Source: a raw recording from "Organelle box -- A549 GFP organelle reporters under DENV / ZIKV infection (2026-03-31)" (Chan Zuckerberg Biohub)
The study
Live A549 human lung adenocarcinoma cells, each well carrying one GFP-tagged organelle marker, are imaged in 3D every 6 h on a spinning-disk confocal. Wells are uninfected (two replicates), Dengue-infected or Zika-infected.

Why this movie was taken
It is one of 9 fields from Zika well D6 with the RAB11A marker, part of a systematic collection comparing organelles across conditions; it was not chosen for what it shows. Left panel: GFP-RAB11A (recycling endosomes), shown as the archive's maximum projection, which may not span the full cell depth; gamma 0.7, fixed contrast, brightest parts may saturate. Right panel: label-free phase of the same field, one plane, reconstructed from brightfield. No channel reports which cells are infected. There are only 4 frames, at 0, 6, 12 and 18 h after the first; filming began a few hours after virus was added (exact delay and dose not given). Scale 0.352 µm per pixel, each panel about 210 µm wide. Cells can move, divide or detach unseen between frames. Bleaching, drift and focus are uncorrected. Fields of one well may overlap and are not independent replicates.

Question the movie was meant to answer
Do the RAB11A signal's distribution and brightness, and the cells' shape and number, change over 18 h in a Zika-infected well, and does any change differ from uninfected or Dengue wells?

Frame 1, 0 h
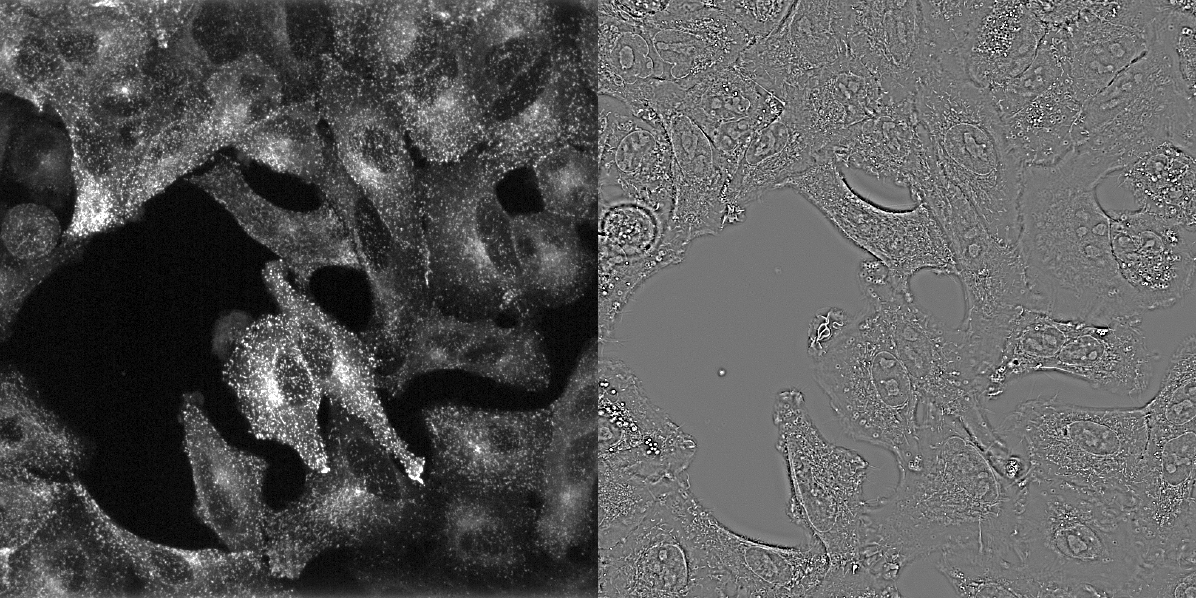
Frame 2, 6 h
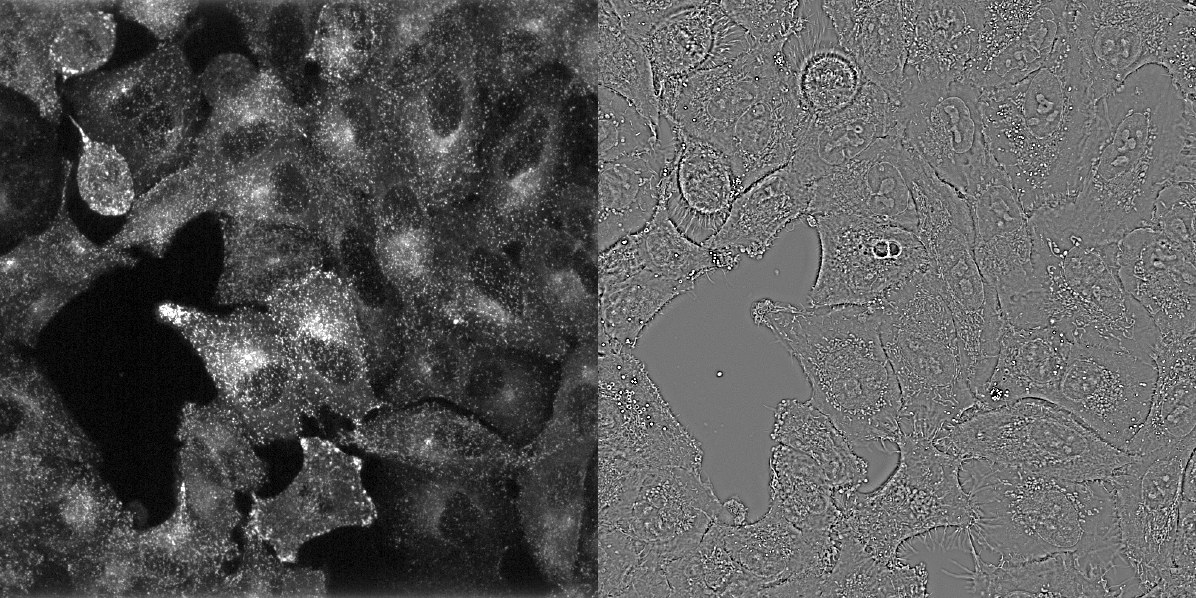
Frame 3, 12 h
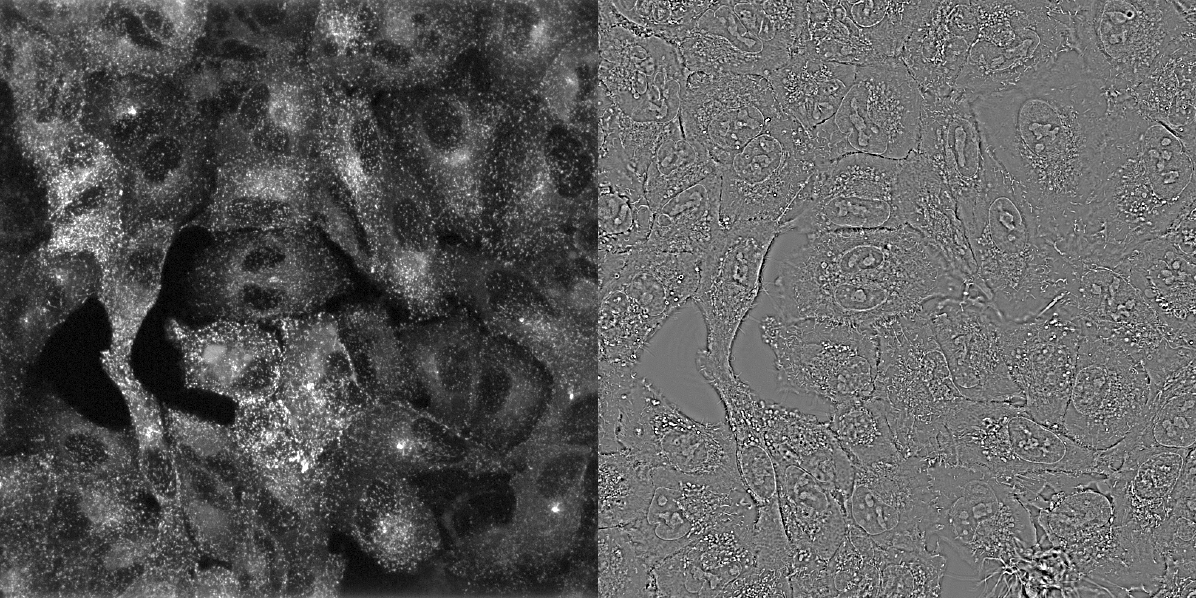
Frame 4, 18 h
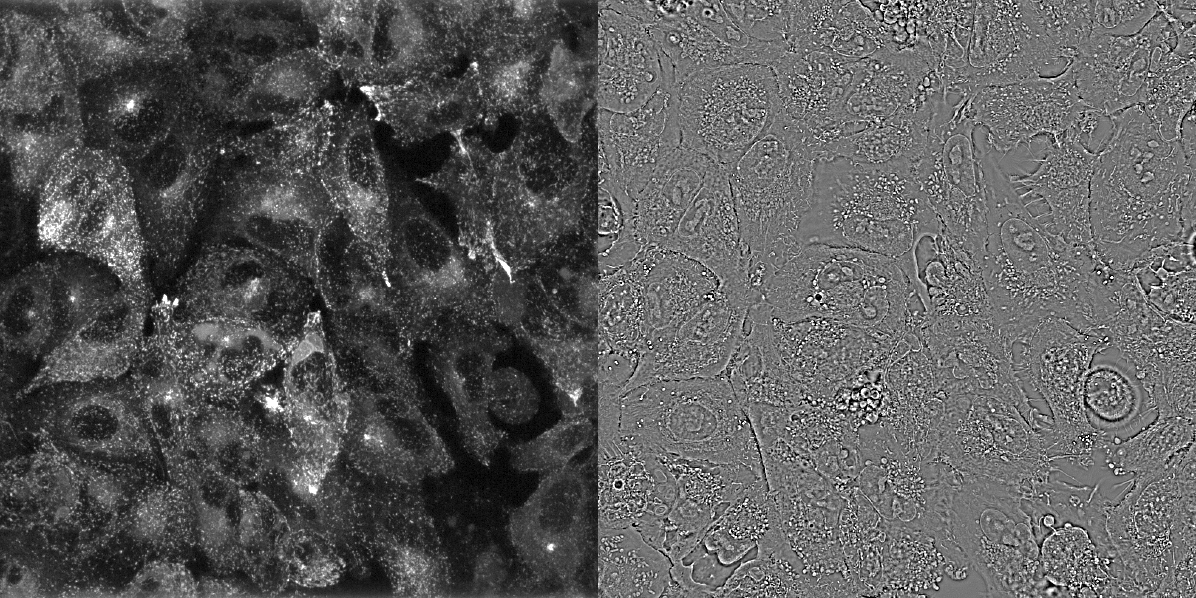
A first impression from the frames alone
Smooth, puncta-poor RAB11A patches replace the grainy juxtanuclear recycling cluster and persist. At 0 and 6 h this cell has a bright, grainy juxtanuclear cluster. At 12 h it instead holds smooth, even patches several µm across, while ordinary puncta remain around them, and patches are still present at 18 h. An even signal differs from a cluster of vesicles. It could be RAB11A held in a cytosolic or condensate-like domain, RAB11A on tightly packed remodelled membrane, or an inclusion caused by too much tagged protein. From other work, Zika gathers ER beside the nucleus, so a replication-site link is possible but is not shown here.

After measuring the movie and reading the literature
Smooth RAB11A bodies beside nuclei in Zika well
In two fields of one Zika-treated well, 7 of 18 image tiles at 18 h held smooth bodies of a protein that normally marks small recycling vesicles, against 0 of 27 uninfected tiles, but whether those cells were infected and what the bodies are was not tested.

The tests that would decide the cause (viral and ER labels, z-slices, FRAP, expression-matched controls, a second Zika well) could not be run on these files. What follows is an observation with an inferred explanation.

RAB11A normally marks small recycling vesicles and their juxtanuclear cluster. In the main field a bright cell shows that grainy pattern at 0 and 6 h. At 12 h the cell in its place, presumably the same one, holds a sharp-edged, flat body about 7 x 6 µm beside the nucleus. It is 2-2.6 times brighter than nearby cytoplasm, with pixel CV 0.09 against 0.49-0.72, and is not saturated. A small grainy spot survives, so replacement is only partial. At 18 h a smooth body remains and the bright neighbour has a two-lobed, rimmed body.

Phase is mixed. The main 12 h body fits a granule-free area and lines outline the neighbour's body at 18 h, but the second 12 h area and the 18 h bodies are not smoother than cytoplasm. A maximum projection could smooth and brighten a thick perinuclear region; sharp edges and the 12 h phase match argue against this for that body, but only z-slices can exclude it.

Similar bodies occur in ZIKV_6, the same well. In shuffled, rotated 18 h tiles scored before unblinding, 7 of 18 Zika tiles were definite (6 of 17 without the index tile), against 0 of 27 uninfected and 0 of 9 Dengue; adding doubtful tiles gives 11, 1 and 1. I had seen the fields, tiles are not independent, and there is one Zika well. Both automated detectors failed to separate conditions, and in shuffled crops one soft uninfected case was scored definite. The claim is therefore an association in two fields of one well.

The favoured explanation, about 55%, is the perinuclear ER-rich replication compartment. Zika ER clusters arise at several sites, merge and converge by the nucleus at about 16-28 h after infection (PMC10754076), and a dense dsRNA-positive ER crescent has been imaged (PMC7708840). Against it, Dengue is reported to do the same, yet the one Dengue field had no definite body. An overexpression inclusion remains possible, since the clearest cells are the brightest; dimmer Zika cells with bodies and bright uninfected cells without them weigh against it without expression matching.

The compartment is known. What may be new is GFP-RAB11A inside or on it: my searches found no such report, though PMC7381349 was not opened. Dengue has been linked to Rab11 membranes by fractionation (PMC7564011), a different structure.

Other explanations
- Overexpression inclusion or aggregate, about 20%. For: the two clearest cells are the brightest. Against: a body in ZIKV_6 is much dimmer (contoured at 22), and bright diffuse cells in un2_5 show none by eye. Not expression-matched.
- Condensate or generic organelle-free cytosolic domain, including stress or dying cells, about 15%. For: smooth and vesicle-poor; blebbing cells occur in the Zika fields. Against: rimmed, septate, line-bounded sister body. Not tested.
- Thick cytoplasm, overlap or projection effect, about 7%. A maximum projection can brighten and smooth a tall perinuclear region, and a soft smooth wedge exists in uninfected un1_3. Against: sharp edges, the flat plateau, phase match of the main 12 h body. Image reduction or compression could soften grain, but neighbouring puncta in the same frame stay sharp. Only z-slices can settle it.
- Well or clonal effect, about 3%. One Zika well only; cannot be excluded.

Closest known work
- Nearest, PMC10754076 (opened, passages): live Zika ER clusters arise at several sites, grow, merge and converge beside the nucleus at about 16-28 h after infection; Dengue also forms them. Same place and roughly compatible timing (the exact delay here is unknown). Differs: ER marker, HeLa; my search for Rab11 in it returned no passage. Left as new: GFP-RAB11A signal in smooth perinuclear bodies, if they are this compartment.
- PMC7708840 (opened, passages): Zika makes a crescent of dense tubular ER, positive for dsRNA and NS2B, in U87 cells. Differs: ER reporters, STED.
- PMC7564011 (opened, passages): Dengue virions co-fractionate with Rab11/TfR/LC3 membranes. Differs: biochemistry, egress carriers.
- PMC12286409 (abstract only): influenza, RAB11A interactome and ER remodelling. Different virus.
- PMC9124743 (abstract opening only): coronavirus and Rab11 recycling endosomes.
- PMC7381349 (abstract opening only): Zika organelle reorganisation; not opened, could hold relevant data.

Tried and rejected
Measurements that went against the reading or did not discriminate:
- Low-CV bright-area detector: fired as often or more in uninfected fields (for example CV<0.08, mean>22 at 18 h: ZIKV_5 4, ZIKV_6 8, DENV_2 2, un1_3 2, un2_5 16).
- Contrast-over-CV detector: at contrast>1.7, CV<0.12, 18 h counts were ZIKV_5 12, ZIKV_6 9, DENV_2 6, un1_3 9, un2_5 11, un1_8 7. No separation; top hits include clusters and edges.
- Shuffled crops at 12-18 h: 7 definite of 60: 6 of 20 Zika, 1 of 30 uninfected, 0 of 10 Dengue. Four of the six Zika crops lie in the index cell or its bright neighbour, leaving 2. Second tier: 6 Zika, 3 Dengue, 1 uninfected.
- Shuffled 18 h tiles: second tier was 4 Zika, 1 uninfected, 1 Dengue. Counting both tiers: Zika 11 of 18, uninfected 1 of 27, Dengue 1 of 9. The p values computed in a check are withdrawn, since tiles are not independent.
- Phase texture: smooth only at the main 12 h body.
- Expression-matched frequency and cell counts were not measured.

